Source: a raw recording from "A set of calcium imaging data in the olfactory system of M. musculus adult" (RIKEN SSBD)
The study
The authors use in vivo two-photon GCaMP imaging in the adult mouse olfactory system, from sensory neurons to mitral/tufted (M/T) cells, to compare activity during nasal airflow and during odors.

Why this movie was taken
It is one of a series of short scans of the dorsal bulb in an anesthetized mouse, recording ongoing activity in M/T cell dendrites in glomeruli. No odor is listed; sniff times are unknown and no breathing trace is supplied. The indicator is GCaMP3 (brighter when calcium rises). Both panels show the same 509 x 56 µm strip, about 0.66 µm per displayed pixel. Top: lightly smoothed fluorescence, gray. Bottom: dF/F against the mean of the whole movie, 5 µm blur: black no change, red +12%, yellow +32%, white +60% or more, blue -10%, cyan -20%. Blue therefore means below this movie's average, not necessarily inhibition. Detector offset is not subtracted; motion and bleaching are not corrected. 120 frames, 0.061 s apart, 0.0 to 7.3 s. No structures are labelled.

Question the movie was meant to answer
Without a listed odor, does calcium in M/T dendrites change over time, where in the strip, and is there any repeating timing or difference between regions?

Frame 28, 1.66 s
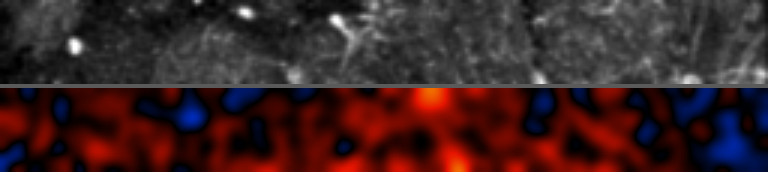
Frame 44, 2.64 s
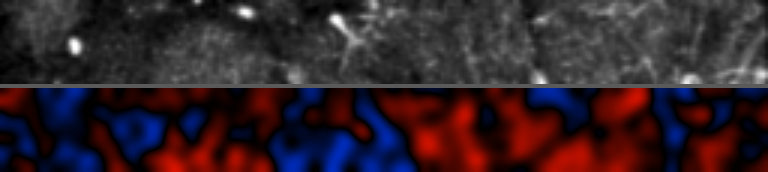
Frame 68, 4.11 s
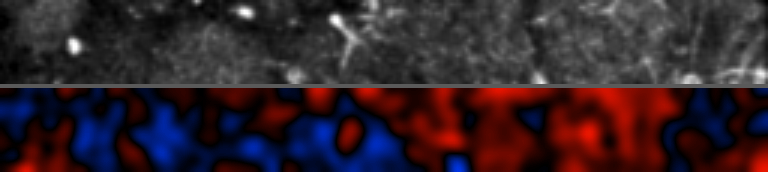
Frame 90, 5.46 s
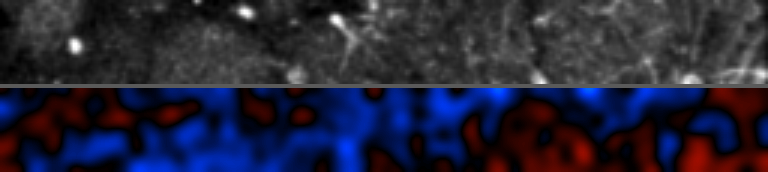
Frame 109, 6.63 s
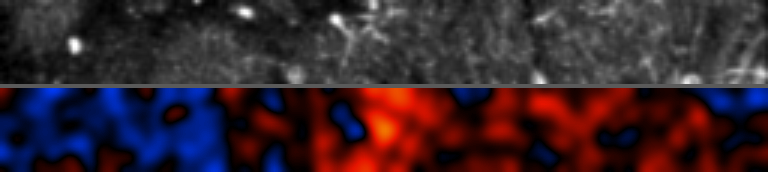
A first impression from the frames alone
Swing phase differs between the two long edges of the strip, in a direction that flips with rise and fall, as line-by-line scanning would cause. Seen: in frames where the patches are rising (2.27, 3.31, 5.46 s), the lower edge is already above average while the upper edge is still below. In frames where they are falling (3.50, 4.17, 6.01 s), the upper edge is still elevated and the lower edge has dropped. A fixed illumination or expression gradient would not reverse sign this way. Established: a raster scan samples lines successively within each 61 ms frame. Inference: if the slow axis runs from upper to lower edge, each frame contains a short time course, and the apparent one- or two-frame rise could be timed below the frame interval. A true phase difference across the tissue would look similar. The kymograph is not perfectly consistent (the dip near 6.7-6.8 s does not follow the simple order), and these are selected frames.

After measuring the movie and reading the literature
Top-to-bottom scanning explains the lower edge's apparent head start
In four of four of these mouse smell-centre recordings the lower edge of the strip seems to brighten and dim about 40 milliseconds before the upper edge, most likely because the microscope scans each frame from top to bottom, so the lower edge is simply recorded later.

Not testable, stated first: the record gives no line time or scan direction, so the cause is inferred, and my line-noise test of the fast axis succeeded in only 1 of 4 movies.

What is seen. Glomerular neuropil in this strip rises and falls about 2.7-2.8 times a second, a rate compatible with breathing or imposed sniffing (untested; no trace exists). The lower edge appears to run ahead in both rise and fall. In the named frames this holds in 6 of 6 for the far patch and 5 of 6 for the near patch; across all frames bottom-minus-top follows the rate of change (r=0.76, 0.57), not the level. The lead over 27 rows is 40 and 34 ms, in 17 of 17 time blocks.

It repeats in 3 of 3 other movies, 7 of 7 chosen patches and 32 of 34 unselected oscillating bins. One delay per row aligns rows best at 1.3-1.7 ms (mean 1.56); no delay, reversed or shuffled orders do worse in 7 of 7. Twenty-eight rows take 44 ms, leaving about 17 ms of the frame for mirror return (inference). Within 5 of 5 uniform patches, timing changes by 0.7-1.0 ms per um down the strip and at most 0.05 along it. A raster scan has that geometry; a tissue wave would have to copy the image axes each time. Processing is not the source: the gray panel, free of dF/F and the 5 um blur, gives the same leads, and planted delays pass the blur.

What went against it. Patch leads differ beyond error (Q=35, df 6). The harmonic test holds in 6 of 7 patches and reverses in one. The frame-wrap test holds in 5 of 7, with one tie and one reversal; in _73, _74 and one _57 patch, the top-bottom difference follows level at least as much as slope. Frames 109-112 break the order. Delay falls with frequency near 2.7 Hz, though a simulated pure delay does so too.

Conclusion. In these four movies the lower edge is most likely not biologically earlier; it is recorded later in each frame (about 95%). Real timing differences probably ride on top: patches along the long axis differ by up to about 55 ms in movie 57, which line timing cannot create. The suggested payoff, a rise timed below the frame interval, was not obtained.

Rows of a scanned image being different moments is textbook; the nearest paper opened, PMC6201912, treats it for eye motion. Only the estimated delay in these files is new, as a technical correction. The probable source paper was not accessible.

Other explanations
1. Real tissue wave, bottom before top, ~1.0-1.5 mm/s: about 3% as main cause. For: also gives a fixed delay and preserves harmonics; not excluded by metadata. Against: needs one direction, similar speed, exactly along the image short axis in 7/7 patches and 4/4 fields, with almost no x component in 5/5. All fields may come from one mouse and orientation, which weakens the four-field argument; the isotropy result is the stronger one.
2. Real tissue timing differences ADDED to scan delay: about 70% as a minor contribution. For: Q=35 between patches; 2/34 oscillating bins, both in the main movie between the left glomeruli and the near patch, have slopes -5 and -10 ms; in _57 neighbouring patches differ by up to ~55 ms along x, which line timing cannot make. Weak signal and mixed waveforms could also cause these; untested.
3. Brain motion: about 1% for row order. Row x-shift ~0.05 px (~0.1 um); its own row slope is positive in 4/4 (14-44 ms), compatible with the scan but mixed with activity. Depth motion was not testable.
4. Noise, selected frames, blur, colour scale or averaging: under 1%. A symmetric blur or mean-subtraction makes no directed lag and the gray panel shows it too.
5. Fixed gradient: excluded for the main movie, where the difference follows the derivative. Level-dependent gradients coexist and are stronger than the derivative link in _73 (0.78 vs 0.40), _74 (-0.65 vs 0.44) and slightly in _57 B (0.49 vs 0.46).

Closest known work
Nearest opened: PMC6201912 (opened with find; abstract), raster-scanned retinal imaging in which motion during one frame warps it. Same: rows of a frame are different moments. Differs: eye motion, not calcium timing.
PMC3871709 (opened with find): galvanometer frame scans about 10-20 Hz for 50-100 lines, about 1 kHz at most; makes 1.56 ms per line plausible. No row-delay analysis in passages read.
PMC7576127 (opened with find): spike timing finer than the sampling interval by modelling; no row timing in passages read.
PMC7378796 (opened with find): breathing-locked calcium in sensory terminals and mitral/tufted cells, 30 Hz resonant scan; same rhythm biology, no row delay in passages read.
PMC3610170 (opened with find): mitral/tufted calcium with sniffing at 4-8 Hz; no row timing in passages read.
PMC4777388 (not opened, abstract only): two-photon images come from sequential raster scans; about noise.
Row delay in laser scanning is textbook (established knowledge). Left as new: only its estimated size in these files.

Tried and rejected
Fast-axis test from line noise: shared row noise at lag 0 is 0.014, 0.091, -0.001, -0.030 (null SD 0.03), so 1 of 4 supports it; inconclusive. An earlier version was not high-passed across rows, so activity could contaminate it.
Row-wise x-motion as an independent clock: 35, 23, 44, 14 ms, all positive, but mixed with activity; not proof.
Row-timed waveform: 6-11% peak to peak; rise takes 29-54% of the cycle (103-195 ms), so it is at or above 1.7 frames; only far, _73 and _74 rise faster than they fall, from noisy peak bins. The reader's hope of a rise timed below the frame interval is not shown.
Delays below 2 Hz were erratic, including negative values, from few cycles.

